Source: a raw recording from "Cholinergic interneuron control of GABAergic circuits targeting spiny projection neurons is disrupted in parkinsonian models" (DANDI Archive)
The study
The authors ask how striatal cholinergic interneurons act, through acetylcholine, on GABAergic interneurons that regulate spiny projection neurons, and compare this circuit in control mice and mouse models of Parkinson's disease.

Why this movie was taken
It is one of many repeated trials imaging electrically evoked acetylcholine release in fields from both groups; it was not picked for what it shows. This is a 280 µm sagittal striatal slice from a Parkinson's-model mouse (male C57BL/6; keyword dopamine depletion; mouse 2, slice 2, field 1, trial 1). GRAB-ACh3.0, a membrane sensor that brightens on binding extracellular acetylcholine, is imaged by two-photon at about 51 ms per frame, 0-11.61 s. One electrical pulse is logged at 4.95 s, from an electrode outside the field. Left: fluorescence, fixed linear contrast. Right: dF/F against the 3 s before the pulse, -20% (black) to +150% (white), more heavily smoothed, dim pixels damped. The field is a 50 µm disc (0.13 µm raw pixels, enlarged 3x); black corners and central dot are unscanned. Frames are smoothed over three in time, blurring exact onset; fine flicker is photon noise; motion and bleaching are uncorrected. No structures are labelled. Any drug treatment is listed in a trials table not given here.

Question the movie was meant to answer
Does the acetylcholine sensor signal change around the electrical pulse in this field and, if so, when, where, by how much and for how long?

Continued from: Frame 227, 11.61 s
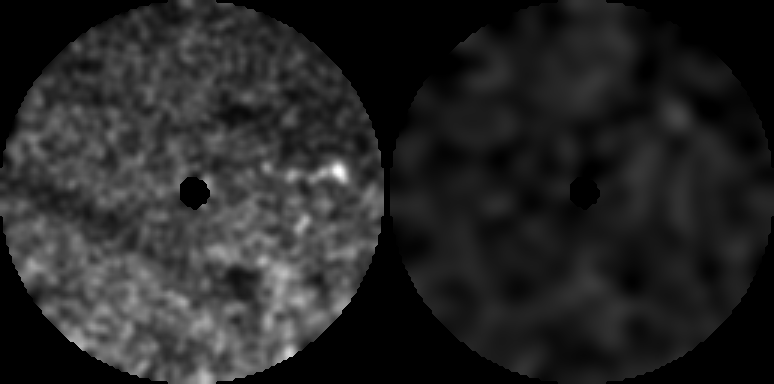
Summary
Cholinergic interneurons fill striatal neuropil with varicose axons. Acetylcholine released from them acts on neighbouring neurons until cholinesterase and diffusion remove it. GRAB-ACh3.0 reports that transmitter, not the neurons' responses.

Until about 4.8 s the tissue showed no release above noise, although steady tone would be hidden. A broad rise appeared at 4.88 s, the 4.95 s pulse response blurred backward by averaging. By 4.98–5.03 s it averaged about 65% over the field, roughly 60–110% in the stronger half but only 20–40% beyond the probable cell body. Many axons probably released together, because separate structures brightened almost at once. The centre led the edge by about a frame, as in other fields of the study, controls included, so this is scan order rather than spread. The signal was falling by 5.09 s, had roughly halved by 5.24 s and was nearly gone by 5.80 s, although one margin lagged until about 5.70 s. Strong and weak tissue lost similar fractions per frame, mostly in place, consistent with local clearance. From 6.32 to 11.61 s there was no second release; a slow decline of a few percent, present before the pulse and in other fields too, is probably bleaching.

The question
Yes: the sensor signal rises once, broadly and briefly around the pulse. Frames from 4.88 to 5.03 s show the rise, 5.09 to 5.80 s the decline, and 6.32 to 11.61 s the return to within about 10% of baseline. The peak came within about 0.1 s, at roughly 60–110% in the stronger half (patches near 130%) and 20–40% in the weaker tissue. Half was lost by about 0.3 s after the pulse, and more than nine-tenths by 0.85 s.

The movie answers this clearly for the whole field, but only partly for exact onset, fine location and true acetylcholine concentration, because of averaging, scan timing, photon noise and sensor kinetics. It cannot show an effect of dopamine loss.

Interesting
1. The neuropil beyond the probable cell body is brighter at rest yet responds less. Its absolute gain is also smaller, about two-thirds of that in the stronger half, so extra unresponsive fluorescence alone cannot explain it. It could have fewer recruited release sites or higher resting acetylcholine. The difference is fairly certain in this trial, and uneven responses also occur in other fields, controls included; its cause is not known. Repeated trials, a moved electrode, saturating acetylcholine and a muscarinic antagonist that blocks the sensor could separate these.

2. The stronger half's outer margin kept more than a quarter of its peak at 5.50 s, against about 15% in the tissue inside it and at the other margins. Local cholinesterase may be sparser or release longer there. An effect of the scan edge looks less likely, but confidence is low from one trial. Recentring the margin, repeating the pulse and partly inhibiting cholinesterase would test this.

3. The bright neurite's swelling barely responded within responding neuropil. It could hold internal or saturated sensor, or autofluorescence; confidence is moderate that its response was weak, low about why. Saturating agonist, antagonist and a spectral scan could distinguish these.

